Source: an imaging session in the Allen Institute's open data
# Inhibitory neurons of visual cortex keep signalling a motionless pattern for more than a minute

A mouse that could not stop licking turned a routine training session into an experiment on staring. Its task was to wait for a striped pattern to rotate and then lick for water. Every premature lick postponed the rotation, and it licked about every two seconds. Each pattern therefore stood on the screen for a median of 28 seconds, and once for 157.

Visual responses are expected to adapt when nothing changes. Yet the inhibitory neurons of this mouse's primary visual cortex kept signalling which pattern was present, about as strongly after a minute as after twenty seconds. They even distinguished two patterns that apparently differed only in which stripes were black, and near the cortical surface that distinction formed a map. On top of this steady signal the same cells pulsed with futile licks, quietened after rewards and climbed again as the wait wore on.

## The circuit and the experiment

Cortical inhibition comes from several families of interneurons. Parvalbumin cells restrain the cell bodies of excitatory neurons, and somatostatin cells restrain their dendrites. VIP cells mainly inhibit other interneurons, while layer 1 cells act on the topmost dendrites. In this four-month-old female, all the families were targeted with the calcium indicator jGCaMP8s. They were seen together but cannot be told apart by label.

Two-photon imaging followed 445 interneurons for an hour, about 11 times a second, in a column 400 µm wide. They lay at eight depths from 30 to 308 µm, which spans layer 1 and layer 2/3. Cells appearing at two depths were counted once. Activity is given as percent change in fluorescence from baseline (ΔF/F), an indirect and somewhat sluggish measure of firing.

The session belongs to the first stage of change-detection training in which water must be earned. A full-screen static grating turns by 90° with no blank in between. Four gratings were used, called here horizontal A and B and vertical A and B. The members of a pair are half a turn apart. In the published protocol a black–white edge lies at the centre of the screen (Groblewski et al., 2020), so half a turn should swap black and white. I infer that swap, and which pair is horizontal, from the protocol and the usual angle convention.

The mouse aborted 94% of 1,631 trials by licking early, and the grating changed only 89 times. Its habitual licking would have earned most rewards anyway, but it did see the changes. On its 72 successes, 76% of first licks came a quarter to half a second after the change, against 22% expected from habit. In the last two minutes it largely stopped responding and missed 11 changes. It ran for about a fifth of the hour.

## The pattern stays in the cells

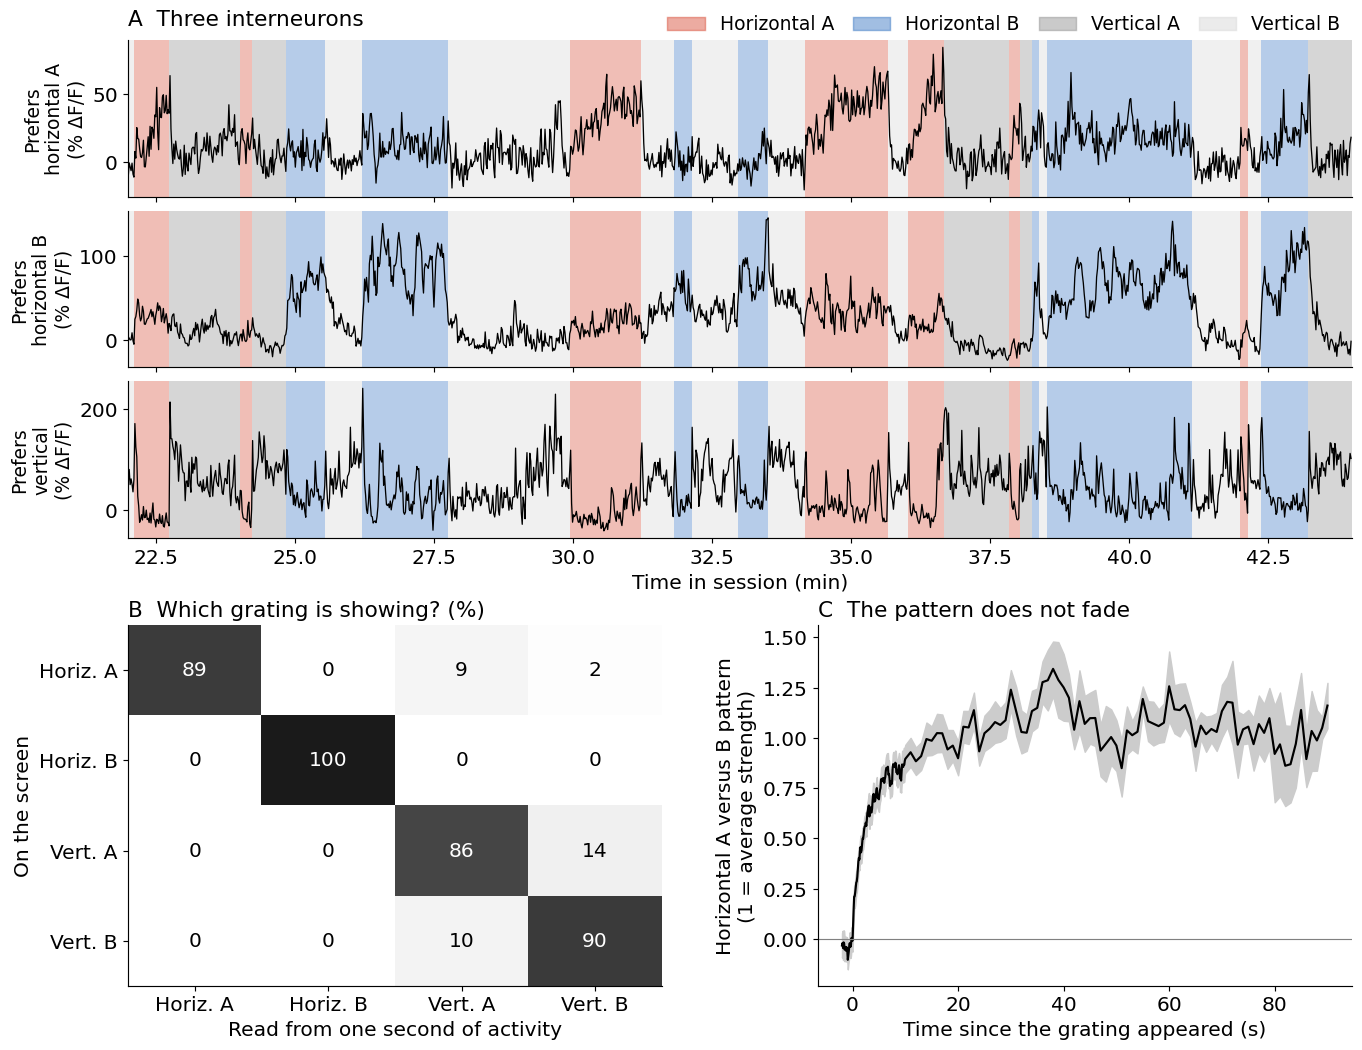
The three cells in panel A are among the clearest. Each rises when its preferred grating arrives, the top one over tens of seconds, and stays raised until the grating leaves. Milder versions were the rule. From six seconds after a change onward, 302 cells (68%) had activity that depended on the grating, allowing for running and slow drift. With the grating labels shuffled, typically none did. The median difference between such a cell's best and worst grating was 16% ΔF/F, and about four in five preferred a horizontal one. Selective cells made up 69% of those at 30 µm, in layer 1, 47% at 92 µm and about 80% from 224 µm down.

Once a grating had stood for six seconds, the cells together identified it from a single second of activity 91% of the time, on presentations withheld from the readout (panel B; chance is 25%). The same readout was near chance in the first two seconds after a change. Accuracy was still 94% between 60 and 100 seconds. It fell to 70% in the seven presentations that lasted longer, with nearly all the errors in three of them. The code was also stable over the hour: a readout learned in the first twenty minutes scored 87% in the last twenty.

Behaviour does not account for this. Running and licking alone identified the grating 24% of the time, while the cells scored 93% with the mouse still and 84% with it running. They also scored 93% after removal of everything they shared with the surrounding neuropil, the mesh of labelled axons and dendrites.

Panel C follows the population pattern that separates the two horizontal gratings. It reached half strength in about two seconds, levelled off by 15 to 30 seconds and was about as strong at 60 to 90 seconds, although only seven horizontal presentations lasted through that span. The slow rise may mostly be calcium accumulating in the cell bodies. Estimates of the underlying firing put the pattern at 60% strength or more from the first second.

The persistence need not be memory, since the grating was always visible. More probably, part of the visual input never adapts away, or small eye movements keep renewing it. Either way, the inhibition reaching nearby neurons would keep a stimulus-specific shape long after the stimulus ceased to be news.

## The cells care where the stripes fall

A cell tuned only to orientation should treat horizontal A and B alike. Instead, 160 cells (36%) distinguished them, and 112 of those preferred A. Only 15 cells (3%) distinguished the two vertical gratings. The gap is not a matter of sampling, because about 130 cells still separated the horizontal pair when given fewer presentations than the vertical pair had. The population as a whole told the horizontal pair apart 99% of the time and the vertical pair 87%.

The horizontal preference was not an after-effect of the previous image. Cells showed much the same preferences whichever vertical grating had come before (correlation 0.79). They seem to report the local arrangement of light and dark, a distinction the task never required.

Why mainly for horizontal stripes? My guess is the eyes. In head-fixed mice about 97% of rapid eye movements are roughly horizontal, and they average about 7° (King et al., 2023). A sideways shift of gaze slides horizontal stripes along themselves and leaves each receptive field under the same stripe. The same shift carries vertical stripes across the receptive field and blurs the difference between A and B. Eye position was not available to test this. Horizontal stripes also sustained more activity in most cells, and the imaged patch might simply have faced a more informative part of that pattern.

## Near the surface, the preference forms a map

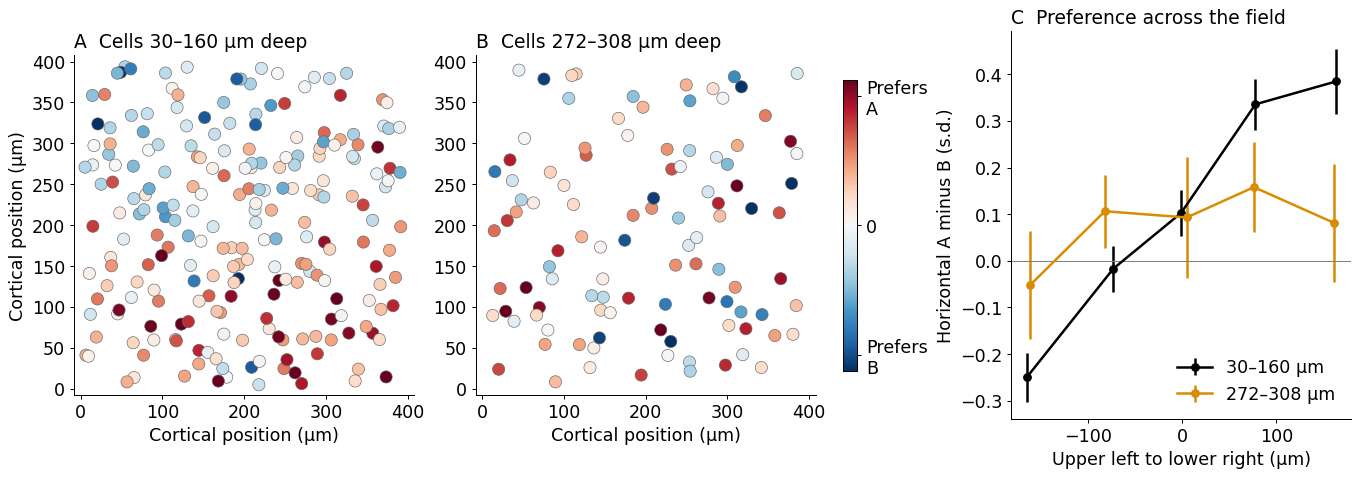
Each dot is an interneuron seen from above, coloured by its preference between the horizontal gratings. Among the 224 cells in the top 160 µm, preference changed steadily across the field, correlating with position at 0.52. On one side about a quarter of the cells leaned towards A. On the other, about 300 µm away, nearly nine in ten did. Across all depths the gradient was stronger than in any of 1,000 shuffles of cell position, and its direction agreed to within 20° between earlier and later presentations.

Visual cortex is known to hold an orderly map of visual space. The likely explanation is that the stripes are printed onto that map, so that one side of the field looks at a dark band while the other looks towards a bright one. Swapping the bands then reverses the gradient. Receptive fields were not measured, so which polarity excites the cells is unknown.

The map faded with depth, in bands chosen after seeing the data. At 192 to 224 µm the correlation with position was 0.36, and at 272 to 308 µm it was only 0.08 among 104 cells. These deepest cells were at least as often selective between A and B as the upper cells (45% against about 30%), and their preferences were as repeatable. Yet neighbours often disagreed.

The neuropil showed the gradient at all eight depths, which raises the worry that upper cells merely borrow its light. Removing all signal shared with the neuropil, a severe test, weakened the upper map to about 0.3 and left the deep cells at zero. Some of the map may thus be contamination, but the contrast between depths survives. One possibility is that upper interneurons average many nearby inputs and inherit the local mean, while deeper ones are dominated by a few strong inputs with preferences of their own.

## A change recruits most cells, whether or not the mouse responds

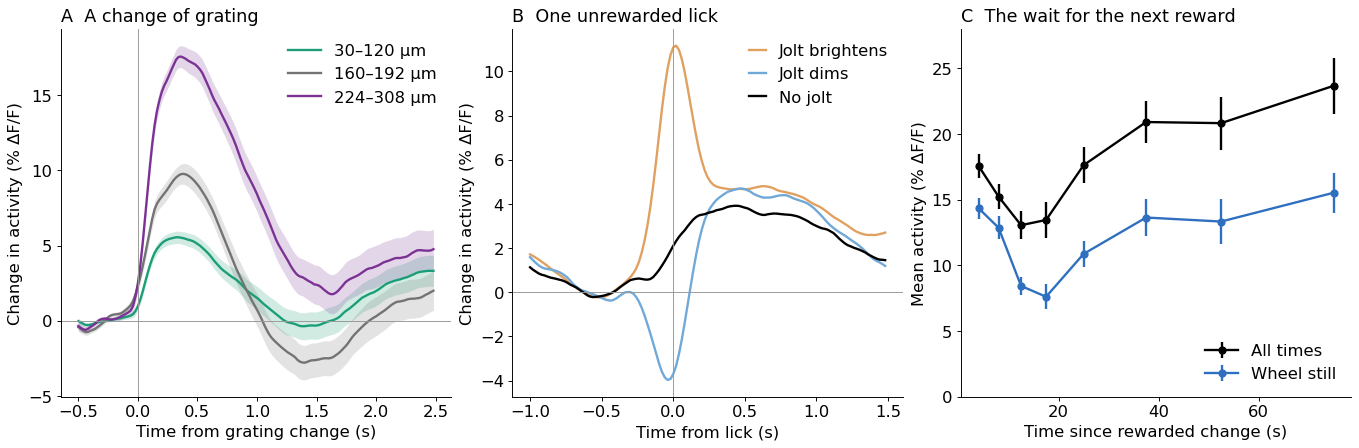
A rotation of the grating produced a brief, widespread burst (panel A). It began within about 50 ms and peaked near a third of a second. By a second and a half it had largely passed if the mouse was drinking, while about half remained after misses. In the first 0.3 seconds, 355 cells (80%) were excited and 16 suppressed. The burst averaged 9% ΔF/F and was of similar size for all four gratings. It was larger at 224 µm and below (14%) than in the top 120 µm (5%), a gap that narrows to about twofold when neuropil light is treated alike at every depth. Its speed and depth profile suit excitation rising from the thalamic input layer.

The burst did not predict the decision. It measured 9.2% on the 77 rewarded changes before the mouse gave up, five of which brought free water, and 9.2% on the 11 misses. Those misses were few and all came at the end, amid more running, but they suggest that the lapse arose beyond this first volley.

The burst did depend on history. It was 7.6% when the outgoing grating had stood for less than 15 seconds and 11.4% when it had stood for more than 50. The trend held after allowing for running, prior activity and time in the session. Something in the pathway therefore changes over tens of seconds even while the held pattern stays level. Inputs that prefer the absent grating may be recovering from their last use. Across the hour the burst showed no reliable decline.

## A futile lick comes with a wave of activity

The mouse made 1,259 bouts of licking well away from any change or reward, a median of 2.1 seconds apart. Most consisted of one or two licks. Among them, 332 isolated single licks reveal two separate events (panel B).

The first is almost certainly mechanical. At tongue contact 180 cells brightened and 123 dimmed in a brief, symmetrical blip with no calcium tail, as expected if the brain is jolted through the focal plane.

The second looks neural. Between 0.35 and 0.9 seconds after the lick, 392 cells (88%) were more active than just before it, and one was less active. The average rise was 4.2% ΔF/F, measured from the lull between one lick and the next. Randomly shifted lick times gave less than 1%. The wave was the same size in cells that the jolt brightened (4.6%) and in cells it dimmed (4.4%), which argues against movement of the tissue. It remained in 297 cells after full subtraction of the neuropil.

A lick involved more than the tongue. A resting mouse nearly always rocked the wheel as it licked, and a running mouse braked, from about 11 to 3 cm/s. In cells free of the jolt, the wave began about a tenth of a second before tongue contact, as the wheel twitched, and larger twitches came with somewhat larger waves. It measured 5.2% when the mouse licked from rest and 1% or less when it was already moving. That suggests a small pulse of movement-related or arousing input rather than a signal specific to licking. During a run that pathway may already be engaged, or the braking may cancel the pulse.

A visual contribution remains possible, since a lick may be accompanied by a twitch of the eye. Cells with large responses to a change tended to have large lick waves (correlation about 0.4). The 13 bouts on a blank screen produced no average wave, although the mouse was often moving then. From rest, the wave was if anything larger on vertical stripes, where sideways twitches should matter most (6.6% against 4.9%), though that difference is uncertain.

## Activity sinks after a reward and climbs back during the wait

The slowest rhythm followed the rewards (panel C, which pools all waits). Mean activity fell to a trough 10 to 20 seconds after a rewarded change, well after drinking had ended, and had largely recovered by 40 seconds. In the 26 waits longer than 45 seconds, it rose from 11% ΔF/F at 8 to 20 seconds to 22% beyond 30 seconds. The rise appeared in 22 of those waits and exceeded every time-shifted control. It involved 331 cells, while only 7 went the other way.

Running is the obvious rival, because locomotion is known to recruit VIP, somatostatin and parvalbumin cells during visual stimulation (Pakan et al., 2016). Here it raised activity in 79% of cells and lowered it in 2%, taking the mean from 12% to 31% ΔF/F. Running explained more of the average cell's second-to-second variance (13%) than the grating did (5.5%) or licking did (under 1%). The mouse also ran more as it waited, for 8% of the early period and 27% of the late one.

But a smaller climb persisted with the wheel still, from 8% to 15% in the 18 waits that allowed the comparison. Licking stayed at about 0.8 licks per second in both periods. My guess is that water briefly settles the animal, and that arousal then builds and reaches the interneurons through acetylcholine or noradrenaline. No pupil measurement was available to confirm it. Reward and grating change also nearly always came together, so slow sensitization to the image cannot be excluded.

## An upper and a lower group part ways

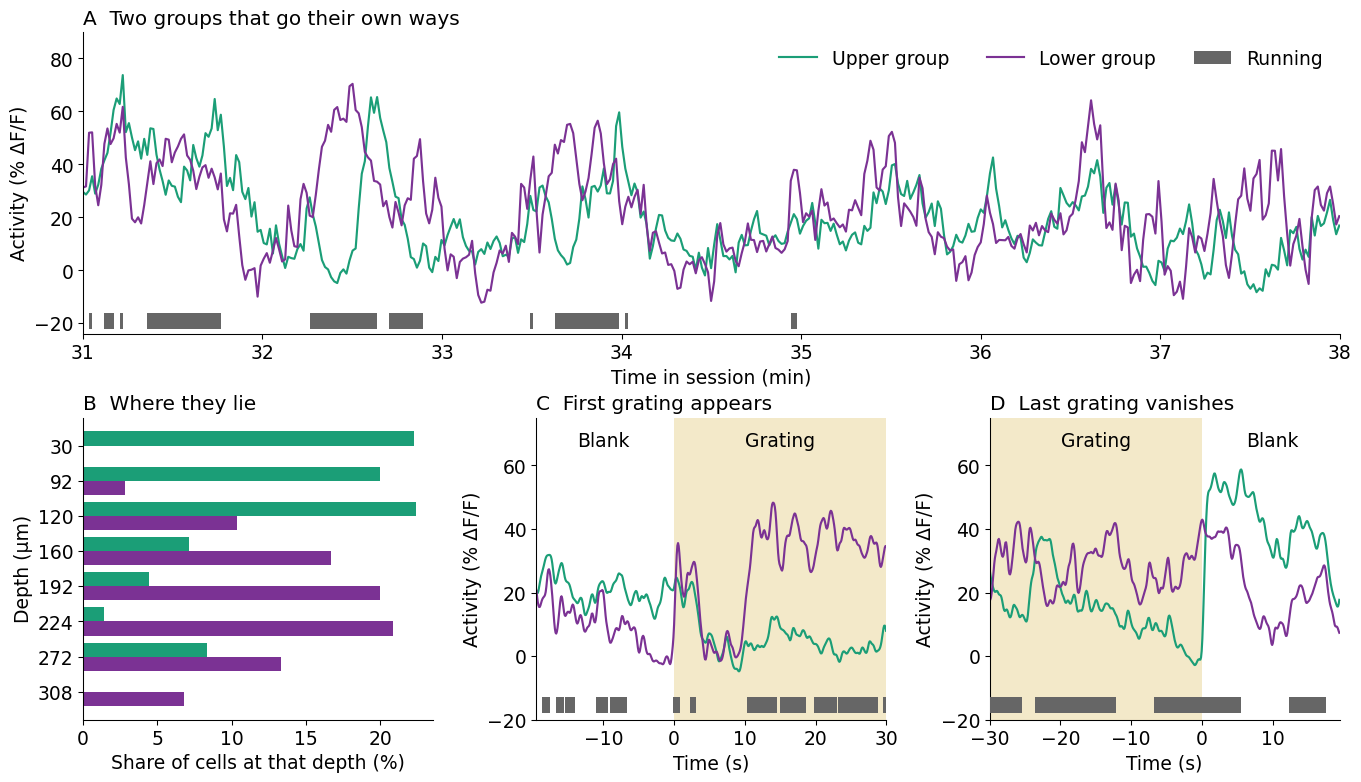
Most of the time the interneurons rose and fell together. One shared fluctuation carried 29% of their variance, and 97% of cells followed it with the same sign. It still carried 27% of what remained after the grating, running and licking were accounted for, so much of the common drive is unexplained.

A weaker fluctuation set some cells against others. The 50 cells at each extreme of it in the first half hour formed two groups, whose behaviour in the second half hour is the test. Their mean activities correlated at only about 0.3, and at about 0.1 when the mouse was still. Two random sets of 50 cells typically correlated at 0.96, or 0.88 if drawn from the same depths as the groups. Panel A shows selected minutes in which one group at times surges as the other collapses.

The groups differed in depth, though depth played no part in choosing them (panel B). In one, 39 of 50 cells lay in the top 120 µm. In the other, 42 of 50 lay at 160 µm or below. They are the ends of a continuum, and the ranking of cells along it was only moderately stable between half hours.

The screen was blank for about 20 seconds at each end of the recording. When the last grating vanished, the upper group jumped within a second or so (panel D). It averaged 40% ΔF/F on the blank, against 11% over the preceding two minutes. The lower group showed no such step and sagged only when the mouse stopped running. After the first grating appeared, the upper group fell by no more than its ordinary fluctuations, and the lower group's lasting rise came only when a run began (panel C). In all, 36 of the upper cells were more active during both blanks than during the adjoining gratings, compared with 4 of the lower cells.

Other work offers candidate identities. High-contrast gratings suppress many VIP cells and excite somatostatin cells, and these two types inhibit each other (Millman et al., 2020). Large gratings also suppress interneurons of the Sncg class (Bugeon et al., 2022). The upper group may be rich in VIP and Sncg cells and the lower group in somatostatin or parvalbumin cells. That is a guess resting mainly on one brief blank, and one result complicates it: both groups were excited in the first moments after a change. Any suppression of the upper group must act more slowly than that shared drive.

## What this session adds

These observations come from one column in one mouse on one day, so they cannot show what learning contributed. They do show that a motionless scene leaves cortical interneurons neither silent nor uniform. Nearly half the variation in their overall level followed the animal: above all its running, and to a lesser degree its licks and the time since its last reward. The differences between cells meanwhile kept a stable record of the stripes on the screen, laid out as a map near the surface and scattered from cell to cell at the greatest depths.

